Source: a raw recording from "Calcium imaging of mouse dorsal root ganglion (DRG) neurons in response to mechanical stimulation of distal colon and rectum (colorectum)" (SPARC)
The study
The authors keep mouse dorsal root ganglia (DRG) connected to the colorectum ex vivo, in 32–34°C Krebs solution, stimulate the colorectum mechanically and then chemically, and image the ganglion neurons to map which ones respond.

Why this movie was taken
It is one of many recordings, made to characterise colorectal afferents across spinal levels; nobody chose it for what it shows. It films the L6 DRG of a 20.8-week male (zymosan group; not explained further). VGLUT2 sensory neurons express GCaMP6f, brighter when calcium rises. The stimulus, read from the file name, is probably graded distension (15 to 60 mmHg); onset times are not recorded. Only a small share of the neurons serve the colon. Top: widefield fluorescence, reduced in size. Bottom: same field, aligned, each spot's rise over baseline relative to its surroundings (black none, white 4%), lightly smoothed; it hides field-wide changes, and movement, focus shifts or debris can light it up. 175 frames, 0 to about 35 s (timing from this mouse's other recordings), one in 12 kept, so brief events can be missed. Scale unknown.

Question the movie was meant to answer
Do any neurons in this ganglion change calcium during the recording, and if so which and when?

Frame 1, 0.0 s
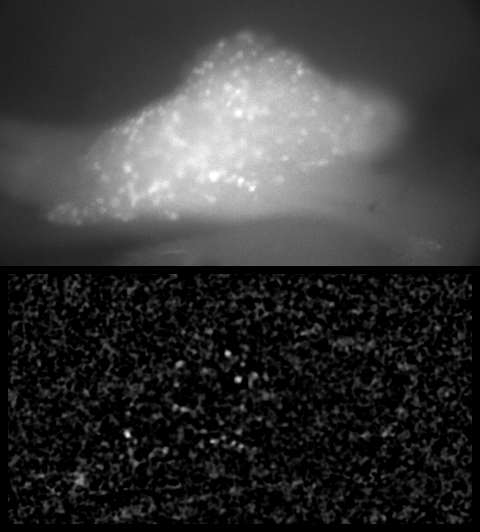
This L6 ganglion houses the cell bodies of sensory neurons whose axons run one way to pelvic organs, skin and muscle and the other way to the spinal cord. The VGLUT2 neurons, mostly glutamatergic afferents including many nociceptors, carry GCaMP6f and show as scattered round somata over a haze of out-of-focus cells. When the colorectum is stretched, mechanically gated channels in afferent endings should depolarise them. Spikes then travel up the axon, and those that invade the soma open voltage-gated calcium channels, so GCaMP6f brightens within a fraction of a second and fades more slowly after firing stops. Graded distension, if that is the stimulus, would separate low-threshold from high-threshold afferents, and only a few of these cells should be colonic.

At the start the ganglion looks largely quiet. Most somata hold a steady resting signal, which reflects reporter level and depth as well as calcium. A few cells, notably two in the upper middle, one toward the tapered end and a short row along the lower edge, sit slightly above baseline. They are among the brightest somata, so early bleaching or a small focus difference could explain this as well as residual or ongoing firing. One frame cannot show a response; later ones must tell whether any cell rises alone.

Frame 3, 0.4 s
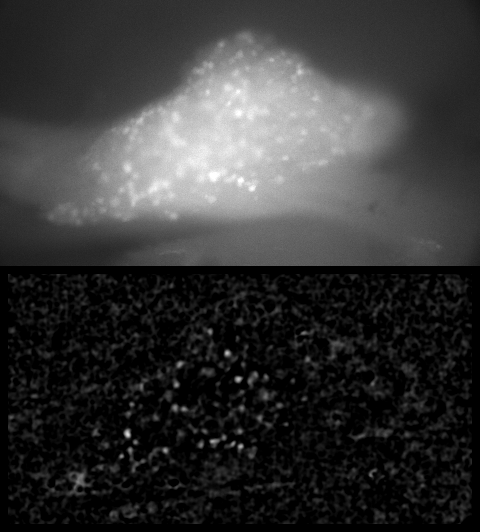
One soma on the upper flank, toward the blunt end, may be starting a calcium rise. It lies in the background at 0.0 s and is faintly raised, by a little over 1% relative to its surroundings, at 0.4 s, while its neighbours stay level. One or two spikes could do this, since GCaMP6f resolves single action potentials in these somata (PMC6513768), but so small a rise needs later frames to confirm it.

The somata that started slightly above baseline, the two in the upper middle, the one toward the tapered end and the row along the lower edge, are still raised by about the same amount, so no vigorous new firing is evident in them, though sparse ongoing spiking could hold calcium steady.

Many other somata across the middle now stand out faintly too, mainly because the background is less noisy; the ganglion has not measurably moved or changed focus. Colonic afferents, being few, should not be raised as such a broad group, so a shared offset from baseline through position, focus or bleaching is likelier.

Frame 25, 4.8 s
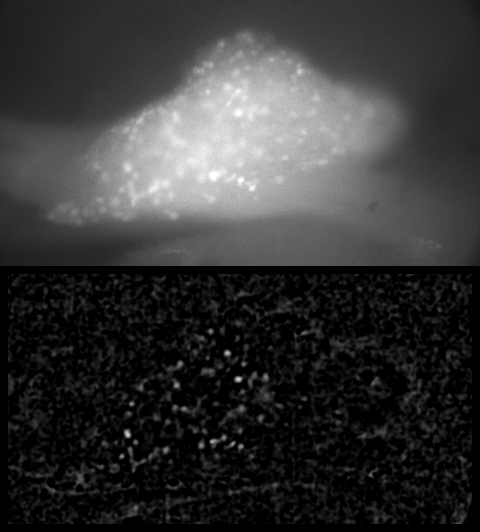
One neuron fires in short bursts here while the rest of the ganglion stays at rest. The small, sharp soma on the upper flank, faint at 0.4 s, peaks near 0.6 s at about 1.6%, sags, then rises again to just over 2% at 1.8 s and fades over the next 2 s, reaching background by about 4.2 s. Two rises with a slow tail in a single soma, while its neighbours and the tissue stay still, are what a few spikes followed by calcium clearance would give. The ganglion has not moved, so nothing marks a distension yet and the firing is probably spontaneous or ongoing, though without stimulus times an unseen stimulus is not excluded.

The two upper-middle somata, the one toward the tapered end and the lower-edge row stay raised by nearly the same small amount, with no step or clear decay. GCaMP6f would fade over a few seconds once firing stopped, so many cells holding constant together fit a shared offset from baseline better. An irregular patch near the tapered tip weakens gradually; it is not shaped like a soma, so slight settling is likelier than falling calcium.

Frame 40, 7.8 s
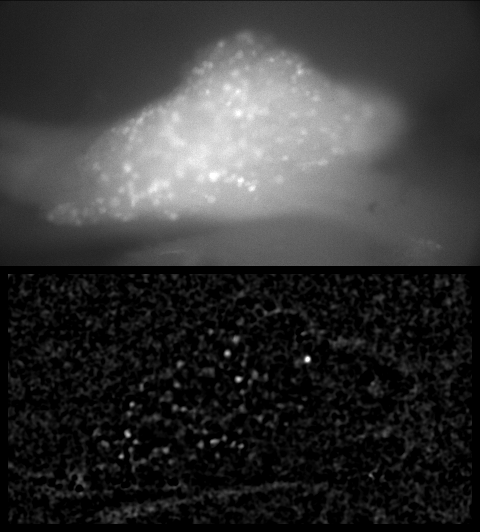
Three neurons raise calcium here, two of them almost together. The soma beside the upper-middle pair climbs first and fastest, from about 5.0 s to a plateau near 3% by 5.4 s, and holds it to 7.8 s, so it is firing steadily. On the upper flank a broad, soft and so probably deeper soma begins between 5.0 and 5.2 s, peaks near 6.4 s and has almost gone by 7.8 s, as a short burst would. Its smaller, sharper neighbour, which burst earlier, starts again near 5.8 to 6.0 s and is still bright, close to the 4% ceiling.

The ganglion scarcely moves, so displacement cannot explain these rises. Two separated cells starting within 0.2 s suggest a common cause, probably the first pressure step reaching the colorectum, with one afferent adapting slowly and the other quickly. In earlier work from such a preparation the steps were 15, 30, 45 and 60 mmHg for 5 s each (PMC6513768).

The sharp soma starts almost 1 s later and was already active, so its tie to a stimulus is weak. The other raised somata show no change.

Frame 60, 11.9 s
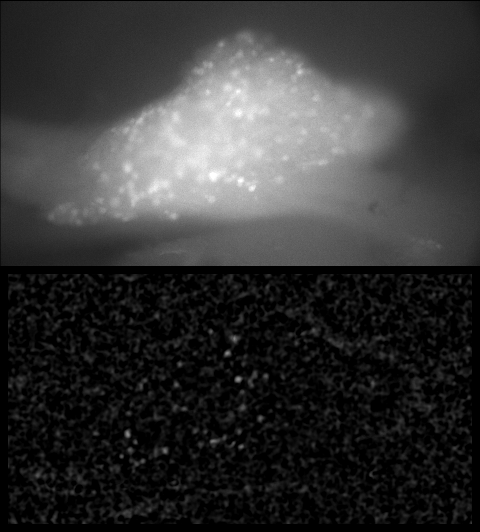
Two neurons stop firing in turn, and one of them then starts again. The sharp soma on the upper flank stays near the 4% ceiling to about 8.9 s, is clearly dimmer by 9.3 s, faint by 10.5 s and almost lost by 11.3 s. Pumps and exchangers clearing calcium, and GCaMP6f releasing it, would give this smooth fall over 2 to 3 s. Its deeper neighbour stays quiet.

The soma beside the upper-middle pair holds its plateau near 3% until about 10 s, roughly 5 s in all, decays to about 1% by 11.3 s, and then jumps back to about 3% by 11.7 to 11.9 s. This is a second response: it rises while the somata around it dim. A held distension, a pause and a second step would give this pattern in a slowly adapting afferent.

From about 11.3 s the ganglion itself begins to shift slightly, and many steadily raised somata dim together with its edges. A second, stronger pressure step could pull on the tissue while recruiting the same neuron again, and this mouse's other distension recording shows the ganglion moving at the same time.

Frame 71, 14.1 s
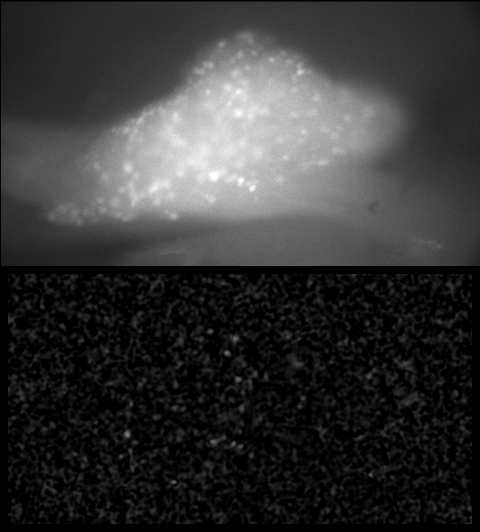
The neuron beside the upper-middle pair keeps firing between 11.9 and 14.1 s: its calcium holds near 3% while its neighbours lose signal, so it is not simply following them. A maintained plateau suggests a slowly adapting ending under sustained stretch. The sharp soma on the upper flank stays close to rest, with no sign that this episode recruits it.

The ganglion holds a small displacement. The upper-middle pair, the soma toward the tapered end and the lower-edge row drop mainly around 11.5 to 12.5 s and then sink slowly, while a soma in the blunt end and a small one on the lower margin begin to rise from about 12 s. A fall in some cells with a matching rise in others, starting together, fits tissue tilting or moving through focus. Bleaching would only lower them, and gradually.

A faint, broad patch appears from about 13.1 s where the soft, deeper responder lies, reaching about 0.9% by 14.1 s. Weak renewed firing is possible, but it is barely above background flicker.

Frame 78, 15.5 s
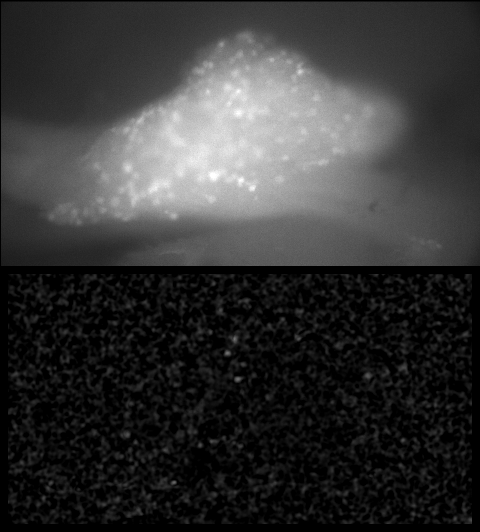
The neuron beside the upper-middle pair remains active from 14.1 to 15.5 s, its calcium staying near 3% with only small undulations, as steady low-rate firing would give. It has now been raised for almost 4 s without clear adaptation.

No other neuron convincingly starts firing. The faint patch on the upper flank fades and is gone by about 14.7 s, so the soft, deeper responder showed at most a weak, brief rise.

The blunt-end soma is more distinct, from about 0.9% to 1.2%, but it has been growing since the ganglion shifted at about 12 s, in step with the small soma on the lower margin. Movement through focus explains that shared slow rise better than spikes. Over the same interval the raised soma toward the tapered end and the lower-edge row sink nearly to background, while the upper-middle pair fades less. Bleaching alone would not give this exchange; slow creep of tissue held under a steady pull probably would.

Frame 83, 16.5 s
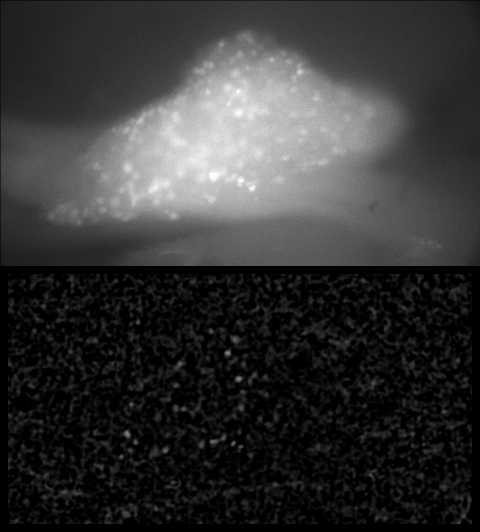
The ganglion slips back towards its earlier position at about 16.3 s, ending a small displacement that lasted almost 5 s. The soma toward the tapered end, the lower-edge row and the upper-middle pair recover together, while the blunt-end soma falls from about 1.1% to 0.4% and the small lower-margin soma also weakens. Separate afferents would be unlikely to exchange signal so neatly and in step, so movement or focus is the cause. This recovery argues against both bleaching and falling calcium as the main cause of the earlier dimming, and leaves the blunt-end soma with no independent rise.

The neuron beside the upper-middle pair does not behave like its neighbours. Its calcium is still near 2.7% at 16.5 s and has not gained from the refocusing, so it probably kept firing for as long as the tissue was displaced. If a pressure step has just ended, its calcium should now decay over about a second. Neither upper-flank responder visibly resumes activity.

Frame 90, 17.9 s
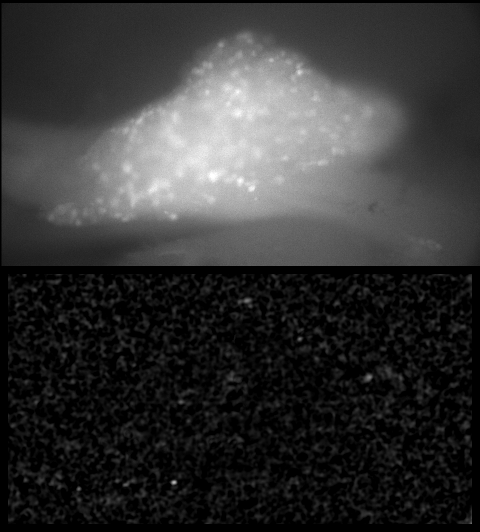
The neuron beside the upper-middle pair stops firing between 16.5 and 17.7 s, then begins to rise again. Its calcium decays from about 2.7% to 1.2% over 1 s while the somata around it strengthen slightly, so the fall is calcium clearance and not shared movement. At 17.9 s it starts upward again, its third onset.

The ganglion moves at that same moment. The upper-middle pair, the soma toward the tapered end and the lower-edge row weaken at 17.7 s and are almost gone at 17.9 s; somatic calcium would rarely fall in so many cells within 0.4 s. A different set appears as they vanish: the blunt-end soma, spots near the crest and upper flank, and small ones along the lower tapered margin. The whole field has shifted, as if the curved ganglion had changed height relative to focus.

Distension pulling on the attached tissue is the likely cause. This mouse's other distension recording, at another depth, shows the ganglion shift within about 0.2 s of the same time. The blunt-end soma again changes with the tissue, so its rise is probably positional.

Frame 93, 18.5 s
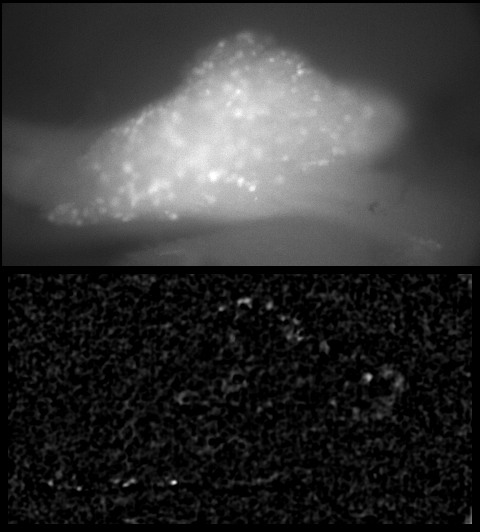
The neuron beside the upper-middle pair raises its calcium a third time, from about 1.9% at 17.9 s to above 3% by 18.1 to 18.3 s, and holds it. The bright somata beside it lose signal over the same interval, so displacement would be expected to dim it, not brighten it. Its plateau is about as high as before although the ganglion has moved further, which separates its firing from the movement.

The ganglion shifts quickly until about 18.1 s and then settles into a new position. Somata at the crest, down the upper flank and along the lower tapered margin strengthen together around the rim. Several of these signals are crescents or partial rings, and a broad arc follows the blunt end's border and a faint line the ganglion's lower edge, none of which firing would explain.

The blunt-end soma brightens slightly, but in step with the arc beside it, so it is not a separable responder. The distended colorectum is probably pulling on the ganglion through the attached nerve. Neither upper-flank responder shows a new rise.

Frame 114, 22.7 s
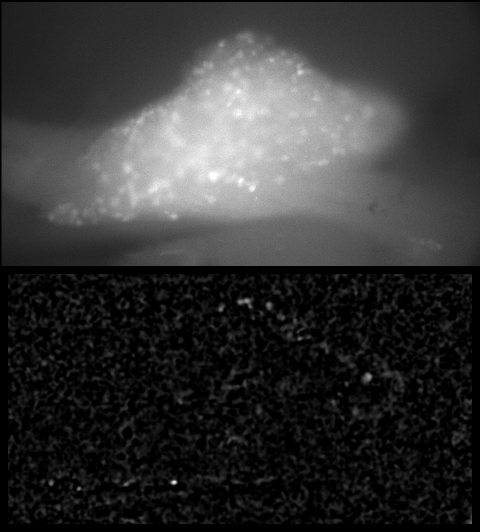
The neuron beside the upper-middle pair fires throughout this interval, holding its calcium near 3% from 18.5 s until about 22 s, with a slight decline to about 2.5% by 22.7 s. This is its third plateau of similar height, each lasting about 5 s, as a slowly adapting, low-threshold afferent would give if pressure were stepped up and held.

The ganglion holds its displaced position for the same period, creeping a little further, then starts back at 22.7 s. The crest and blunt-end somata strengthen slowly together with that creep, and faint rims surround dark somata across the middle, as expected when cell bodies blur out of focus.

At 22.7 s the crest, halos and blunt-end arc weaken together, and the blunt-end soma dims with them, so it still has no time course of its own. One small soma on the lower margin stays bright, probably because it lies where slight displacement matters most.

A hold and release timed like the neuron's plateau is best explained by a distension step tugging on the nerve; bath or stage movement would not make one soma fire in step.

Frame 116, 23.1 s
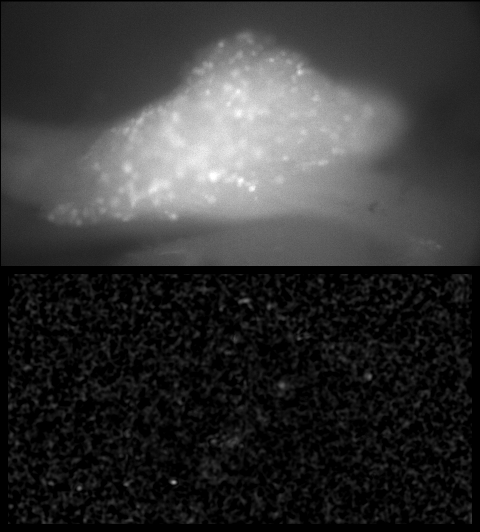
The neuron beside the upper-middle pair is probably ceasing to fire as the ganglion settles back. Its calcium slips to about 2.4% by 23.1 s, below its plateau, while most of the displacement has already reversed. That lag is expected if firing stops with the release of pressure and calcium is then cleared over about a second.

No other neuron convincingly starts. A soft, rounded spot in the interior of the blunt half, between the upper-middle cells and the blunt-end soma, is faint at 22.9 s and a little clearer at 23.1 s, but it reaches only about 0.3 to 0.4%, within the background fluctuation. Deep light redistributing as the tissue refocuses is likelier than firing. A more diffuse patch above the lower-edge row, too broad for one soma, grows in the same 0.4 s and supports that reading.

The crest cells, the small lower-margin soma and the blunt-end soma keep dimming together, which further weakens the blunt-end soma as a responder.

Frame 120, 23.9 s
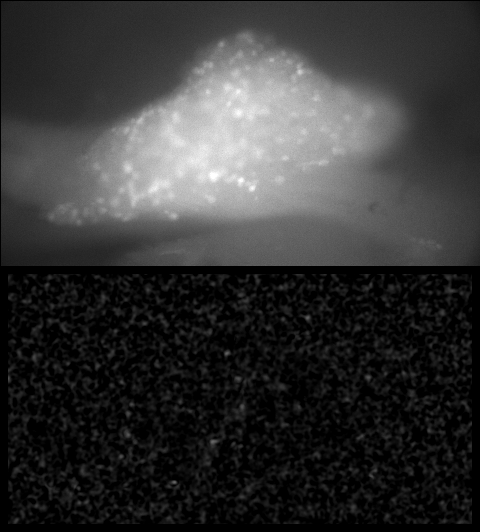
The neuron beside the upper-middle pair lets its calcium fall from about 2.4% to 1.6% between 23.1 and 23.9 s, so it has stopped or nearly stopped firing. The surrounding somata are doing the opposite: those in the upper middle, toward the tapered end and in the lower-edge row faintly re-emerge as the ganglion returns towards its earlier position. Refocusing should have raised this soma too, so its decline reflects calcium clearance.

No other neuron sustains a calcium response. The soft interior spot in the blunt half is faint at 23.5 s and lost by 23.7 s, too brief and too weak to separate from light redistributing as the tissue moved. The crest cells and the blunt-end soma sink towards background, and the small lower-margin soma fades from bright to barely visible. This exchange between the two sets supports a reversible displacement and leaves the blunt-end soma with no rise of its own. Neither upper-flank responder visibly fires again.

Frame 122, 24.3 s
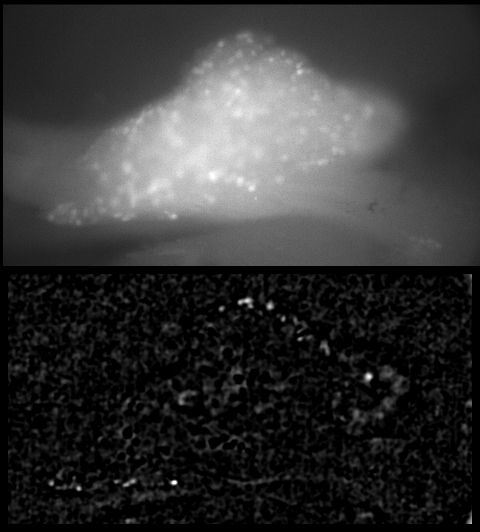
The ganglion is displaced again at 24.1 to 24.3 s, this time further than before, and no neuron has yet answered. The soma beside the upper-middle pair is at its lowest since the previous displacement, about 1.3%, as expected at the end of a pause in firing.

The crest somata, the small soma and its neighbours along the lower tapered margin, and the blunt-end soma emerge faintly at 24.1 s and strengthen by 24.3 s. Dark somata with pale rims reappear in the middle as central cells blur. The same cells change in the same pattern as at 17.9 to 18.5 s, only more strongly: by 24.3 s the change in the ganglion's pattern already exceeds that during the last hold. Movement through focus explains this better than separate afferents being recruited together. The blunt-end soma is bright slightly before the arc beside it, but it still rises with the crest and lower-margin cells.

Displacements that start about 6.4 s apart, at roughly 11.4, 17.8 and 24.2 s, and grow each time are what graded distension tugging on the nerve should give. This mouse's other distension recording has the same timing, so bath or stage movement is unlikely.

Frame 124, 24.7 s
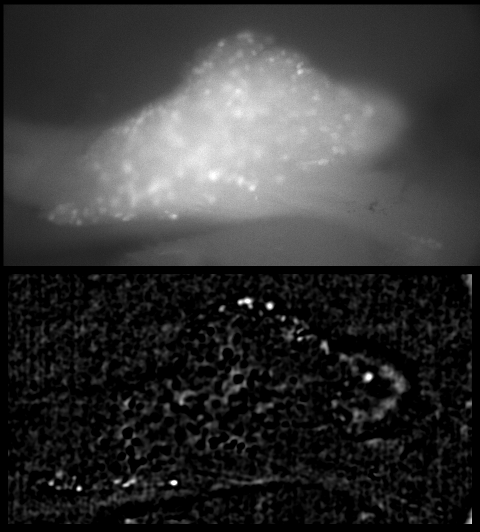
The neuron beside the upper-middle pair fires again, its fourth onset: calcium climbs from about 1.4% at 24.3 s to 3% at 24.7 s. The somata around it are blurring and losing signal, so displacement alone would not raise it. It follows the tissue's movement by only a few tenths of a second, as it did at about 17.9 s, which fits an afferent answering each pressure step.

The ganglion moves a little further into its displaced position. The arc around the blunt end strengthens and gains a dark band just outside it, and the line along the lower edge acquires a similar dark partner. Paired gain and loss across a border is what a shifting tissue edge produces, whereas calcium would rise inside somata.

The crest somata brighten a little more and the small lower-margin soma stays bright. The blunt-end soma is near the 4% ceiling, so a further rise could be hidden, but it still belongs to the group that changes with movement. Neither upper-flank responder shows a separable new rise.

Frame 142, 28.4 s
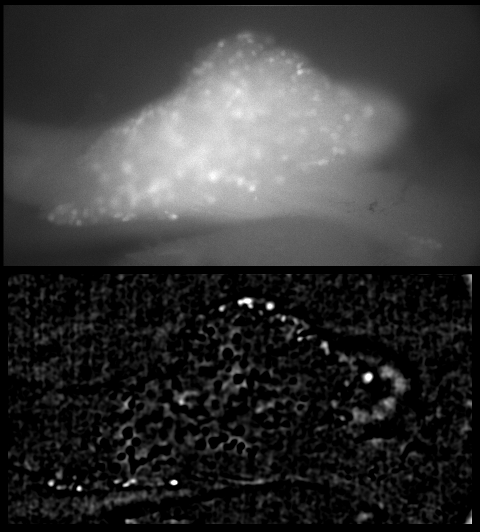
The neuron beside the upper-middle pair fires through the hold, its calcium near 3.5% around 25 to 26 s and easing to about 2.6% by 28.4 s. The slow sag suggests slight adaptation, though blurring of the cell by displacement could contribute. Its peak is about the same as in earlier episodes although the ganglion is displaced further. Its firing therefore hardly grows with the pull, as expected of a low-threshold afferent already near its maximum, or the indicator is not reporting higher rates in proportion.

No other neuron clearly starts. The soft responder on the upper flank shows a brief rise of about 1% near 27.4 s, too weak and too short to count while the tissue is displaced.

The ganglion holds its position with slow further creep. The crest somata and those along the lower tapered margin keep nearly constant signals, and the defocused central cells keep their dark bodies and pale rims. The blunt-end soma stays near the 4% ceiling, which could mask a further rise, but a plateau shared with the rim cells gives it no independent time course.

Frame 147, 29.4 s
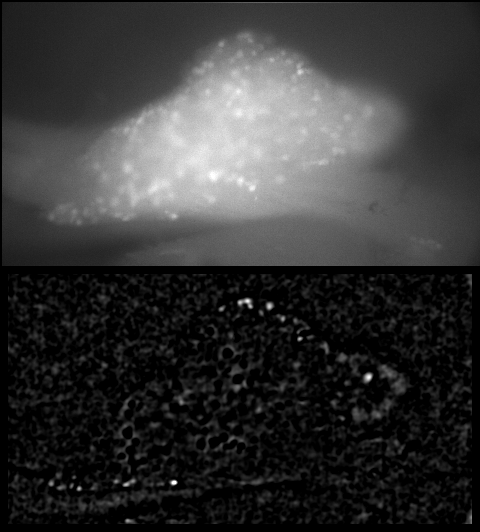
The neuron beside the upper-middle pair is still active between 28.4 and 29.4 s, its calcium holding at about 2.6 to 2.9%, and it has not yet begun to decay when the tissue lets go. The ganglion keeps its displaced position until about 29.2 s, then starts to return. By 29.4 s the crest somata, the blunt-end arc and the pale rims around the blurred central cells have weakened together; calcium clearance in separate neurons would not also fade rims and a tissue border within 0.2 s.

The blunt-end soma dims in the same step, yet stays brighter than the arc, while the small lower-margin soma changes little. Neither upper-flank responder shows a clear response; a flicker of under 1% at the soft one near 29.2 to 29.4 s coincides with the movement and cannot be counted.

This displacement came on fast, held for about 5 s and released fast, like the earlier ones. That matches the 5 s pressure steps described for such preparations (PMC6513768) better than a gradually rising and falling contraction.

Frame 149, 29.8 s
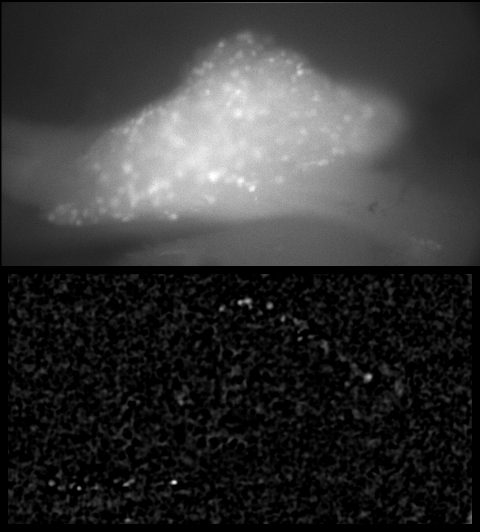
The neuron beside the upper-middle pair begins to lose calcium, from about 2.9% at 29.4 s to 2.1% at 29.8 s, just after the tissue is released. Refocusing should brighten this soma if anything, so its firing has probably slowed or stopped as the pressure falls.

No other neuron starts firing, and the ganglion keeps returning. The blunt-end arc, the line along the lower edge and the pale rims around the central somata sink almost to background together. The central cells are therefore refocusing, although the upper-middle pair and lower-edge row have not yet re-emerged above baseline.

The blunt-end soma dims mainly by 29.6 s, then nearly holds, outlasting the arc beside it. Slow calcium clearance could leave such a remainder, but the crest somata and the small lower-margin soma also persist. Small, sharp somata probably keep a measurable signal at a displacement too slight to show along broad, blurred borders, so this lag alone does not make the blunt-end neuron a responder. If its signal outlasts those companions once the tissue is still, that would favour real calcium. Neither upper-flank responder visibly fires again.

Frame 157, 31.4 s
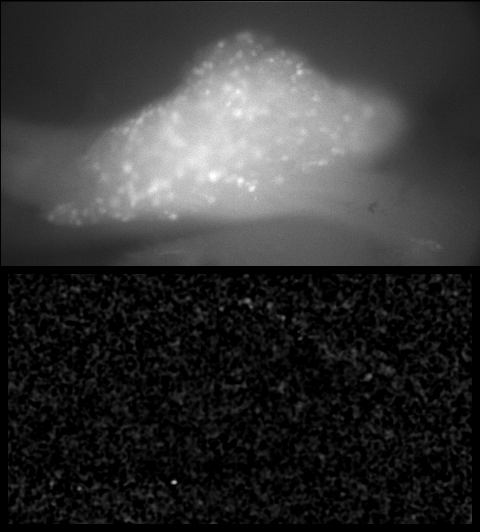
The neuron beside the upper-middle pair returns towards rest: its calcium falls from about 2.1% at 29.8 s to about 1% at 31.0 s and stays there to 31.4 s. The decay over a second or so after the release resembles those that followed its earlier plateaus, so its firing very probably ended with this step.

No neuron starts firing, and the ganglion finishes its return with a slow creep after the fast first step. The blunt-end soma fades gradually to a faint remnant. The crest somata and most of the lower-margin cells fade over the same 1.6 s, while the small lower-margin soma stays the brightest of all. The blunt-end signal therefore does not outlast its movement-sensitive companions. Tissue relaxing viscoelastically after a pull would probably produce this shared tail.

The upper-middle pair and lower-edge row have barely returned above baseline, so the ganglion may be resting in a slightly different position than before, or bleaching has lowered them.

A faint, diffuse haze appears on the upper flank between crest and blunt end at 31.2 to 31.4 s. It is broader than one soma, so residual refocusing is likelier than renewed firing there.

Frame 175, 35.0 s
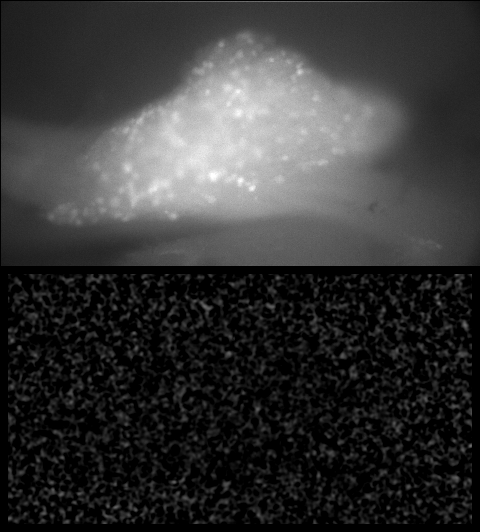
The neuron beside the upper-middle pair raises its calcium once more, this time without any displacement: from about 1% at 32.2 s to 3% by 33.4 s, staying near there to the end. Its rise is slower than the earlier ones and no tissue movement marks a stimulus, so spontaneous firing or a small contraction of the colorectum is possible.

The ganglion otherwise ends close to rest and still settles slowly. The small lower-margin soma stays bright until about 33.2 s and weakens by 33.8 s, the crest mostly sinks by 33 s, and the blunt-end soma holds a faint remnant, all fading gradually like relaxing tissue. The upper-flank haze fades without condensing into a soma.

Overall, one neuron tracks the recording's steps: it rose at about 5.0, 11.5, 17.9 and 24.4 s, held for about 5 s each time and decayed between. The last three rises came with growing displacements of the ganglion, so it is probably a low-threshold colorectal afferent. The soft upper-flank neuron responded clearly only at 5.2 to 7.8 s. The sharp one fired in bursts from 0.4 s and again at about 6 to 11 s, but not in the later steps, so its link to distension is doubtful.

